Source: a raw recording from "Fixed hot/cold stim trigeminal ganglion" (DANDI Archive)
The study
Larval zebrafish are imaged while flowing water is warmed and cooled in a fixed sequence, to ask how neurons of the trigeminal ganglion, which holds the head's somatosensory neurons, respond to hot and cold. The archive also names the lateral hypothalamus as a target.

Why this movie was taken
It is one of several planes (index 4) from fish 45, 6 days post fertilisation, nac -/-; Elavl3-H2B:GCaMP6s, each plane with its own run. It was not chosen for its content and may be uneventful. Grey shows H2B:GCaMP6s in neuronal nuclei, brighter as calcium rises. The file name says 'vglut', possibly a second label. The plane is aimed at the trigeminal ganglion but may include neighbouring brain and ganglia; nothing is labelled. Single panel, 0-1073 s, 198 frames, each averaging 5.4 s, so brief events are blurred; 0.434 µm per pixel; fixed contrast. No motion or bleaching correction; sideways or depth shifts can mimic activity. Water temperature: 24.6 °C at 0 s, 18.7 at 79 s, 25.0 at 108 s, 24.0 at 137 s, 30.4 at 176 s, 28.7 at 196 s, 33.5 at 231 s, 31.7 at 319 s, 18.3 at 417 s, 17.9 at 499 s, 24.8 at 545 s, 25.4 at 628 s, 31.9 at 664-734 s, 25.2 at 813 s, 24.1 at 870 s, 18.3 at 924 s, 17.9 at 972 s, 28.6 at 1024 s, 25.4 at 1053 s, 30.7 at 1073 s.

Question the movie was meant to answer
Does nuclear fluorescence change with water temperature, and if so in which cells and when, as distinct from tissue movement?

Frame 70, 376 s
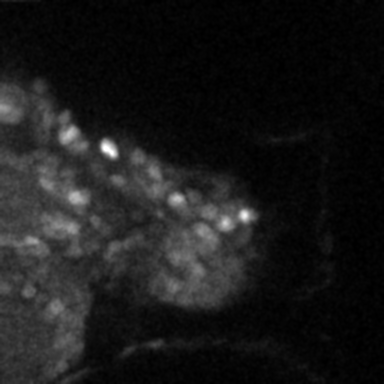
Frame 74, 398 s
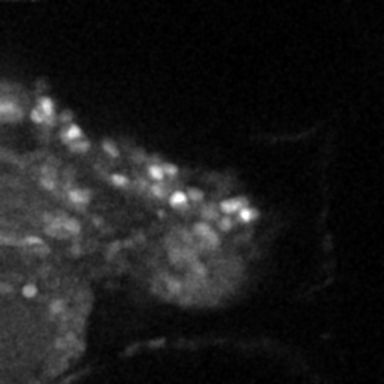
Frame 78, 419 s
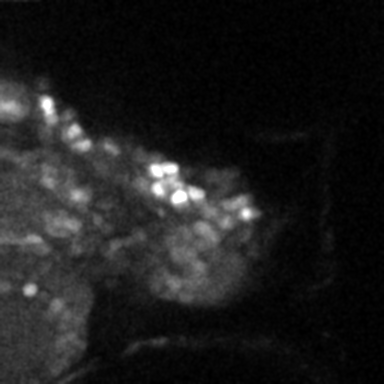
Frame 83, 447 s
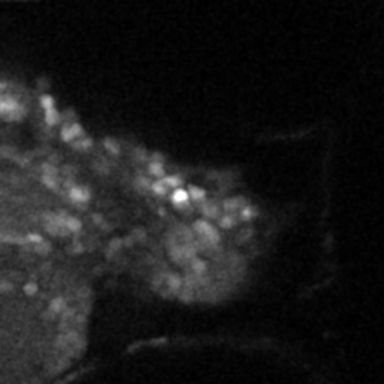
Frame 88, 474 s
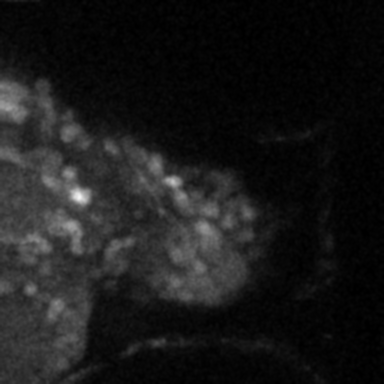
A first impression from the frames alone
Cooling to the same cold recruits different neurons depending on starting temperature. Seen: as water falls from 31.7 to 18.3 °C, a tight group of about five or more junction nuclei becomes bright or saturated by 419 s. As water falls from 24.1 to 18.3 °C, one junction nucleus saturates by 920 s and only one more forward strip cell joins by 948 s, while several extra cells light along the outer, forward edge. The section looks similar at 419 and 920 s. The first cooling, from 24.6 °C, also recruited few junction cells. Inference: these neurons may encode the size or rate of the drop, or be sensitised by preceding heat, rather than reporting absolute cold. The different outer-edge set suggests recruitment is rerouted, not merely scaled. Small depth differences and adaptation over the session remain alternatives.

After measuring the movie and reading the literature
Longer cooling lights a cluster shorter cooling spares
In one imaging plane of a larval fish's head sensory ganglion, cooling to 18 °C from 32 °C lit four neurons that stayed dim when cooling to 18 °C began at 24 °C, but the controls did not carry over to the other recordings, so the cause is open.

The test this claim most needs, cooling to the same cold from randomised starting temperatures at matched rate and with repeats, cannot be run on these data. The best substitute came out against generality: comparing only the stretch that all coolings share, 23.8 to 20 °C, the second cooling is stronger in the main movie (18 of 25 cells, p=0.0025) and in none of five others.

What is seen is narrower. The water was cooled to about 18 °C three times, from 24, 32 and 24 °C. In this plane, four of six junction nuclei were strong in the second cooling and weak in the third (0.90-1.00 against 0.28-0.49), and two were at the clipping limit in both; three strip cells behaved like the four. One of the four peaked during the 18 °C hold. Focus is unlikely to explain the group: 80 static nuclei kept a median 94% of their brightness (5-95% 0.70-1.04), though the texture match at 20-22 °C is only 0.77.

The outer-edge rerouting does not stand. Three of four outer cells also fired in the second cooling, and the fourth fired twice in steady 25 °C water. The two matched coolings do not share cells better than the mismatched pair (r 0.31 and 0.48), so differences in cell identity may be trial variation.

At 20-22 °C the main movie averaged 0.060, 0.217 and 0.046 in the three coolings, the second above both others in 18 of 25 cells. The sign repeats in five of five movies, significantly only in three, all from the same fish. In those planes the excess is built before 24 °C, as a longer ramp through more temperatures and a slowly decaying nuclear signal would give. An apparent 3.3 °C warmer onset shrank to 1.0 °C when the range was equalised (27 of 40 pairs; 12 of 13 in the main movie, 15 of 27 elsewhere). Drop size alone fails too: after a 5 °C fall the long ramp gave less than the first cooling in six of six movies.

A history-dependent cold response remains the likeliest single reading for the main movie, at about even odds; wider range with accumulation, and trial variability, are the rivals. Mechanism and coding are untested. Cold endings that detect change, sensitive to size and rate of drop, are already described in mouse cornea (PMC4591370). What is left is one clear, unrepeated contrast in one plane of one larva. The record reports no results and no source paper was found. Averaging and clipping could not make the same nuclei bright in one cooling and dim in the other, but they blur onset and hide differences among saturated cells.

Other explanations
(a) Wider range crossed plus accumulation: some cells start above 24 °C on the long ramp and the slow signal persists. For: excess vanishes in the shared range in 5 of 5 other movies. Against: excess persists there in the main movie (18 of 25). About 25% as full cause in the main movie, about 60% for the other movies.
(b) Trial-to-trial variability, spontaneous or touch-driven firing. For: c1 and c3 patterns (matched coolings) correlate no better than c2 and c3 in the main movie (0.31 vs 0.48); one junction cell fires in the hold; the c3-only outer cell fires in steady water. ROI selection biases these r values down. About 15% for the junction group, about 70% for the rerouting.
(c) Depth or lateral shift. For: jumps near frames 41 and 105; c2-c3 texture 0.77 at 20-22 °C; some static nuclei fall to 0.51. Against: median 0.94, while the junction cells fall about 2-3.5-fold and neighbours stay saturated. About 5% for the group, higher for any one nucleus.
(d) Run-down or adaptation over the session. Against: c1 is as weak as c3 in the main movie. For: c1 is the worst depth match (0.71), and in fish 45 plane 0 c1 is below c3 (8 of 27 above, p=0.005). About 5-10%.
(e) Sensitisation by recent heat: inseparable from starting temperature; part of the history account.
(f) Absolute threshold alone, without accumulation or history: fits poorly in the main movie, about 5%.

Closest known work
Nearest: PMC4591370 (opened), model and mouse corneal cold endings: cold-sensitive endings detect change rather than temperature; response depends on size and rate of drop; desensitisation shifts the firing range. Same: history-dependent cold response. Differs: single endings and a model, mouse. Left as new: only that a few trigeminal-field nuclei in one plane of one larval zebrafish respond unequally to two coolings with the same end point; the coding claim is not established.
PMC1087877 (opened): review; cold receptors and TRPM8 currents adapt in prolonged cold. No zebrafish or population data.
PMC5492152 (opened): mouse cutaneous fibres, dynamic and static cold responses, varied thresholds. No varied starting temperature in the passages read.
PMC5025543, PMC9130462 (search abstracts only, not opened): zebrafish heat/cold behaviour; mouse trigeminal response to 18 °C. No matching test in the abstracts.

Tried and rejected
Focus change as full cause: not supported for the group. Steady run-down: not supported in the main movie. Pure drop-size code: rejected, 5 °C drop gives less in c2 than c1 in 6 of 6 movies. My own first claim that the effect holds across fish, and the 3.3 °C onset shift: withdrawn after the restricted-range control. Reproducible cell sets: not shown. Peak amplitudes across movies, c2>c3: 18 of 27 (p=0.052), 19 of 25, 18 of 24, 16 of 31 (p=0.57), 20 of 25 (p=0.052), 17 of 24; range and selection effects apply. Slow-cooling comparison at 734-870 s: not informative, baseline drift crosses my threshold. First registration script failed, rerun.
Processing: averaging 13 frames (5.4 s), smoothing and fixed contrast cannot create a bright/dim difference between the same nuclei, but blur onset by about 0.8 °C, clip bright cells at 1.0 (hiding differences among them) and mix neighbours. Fixed ROIs after rigid registration do not correct depth.

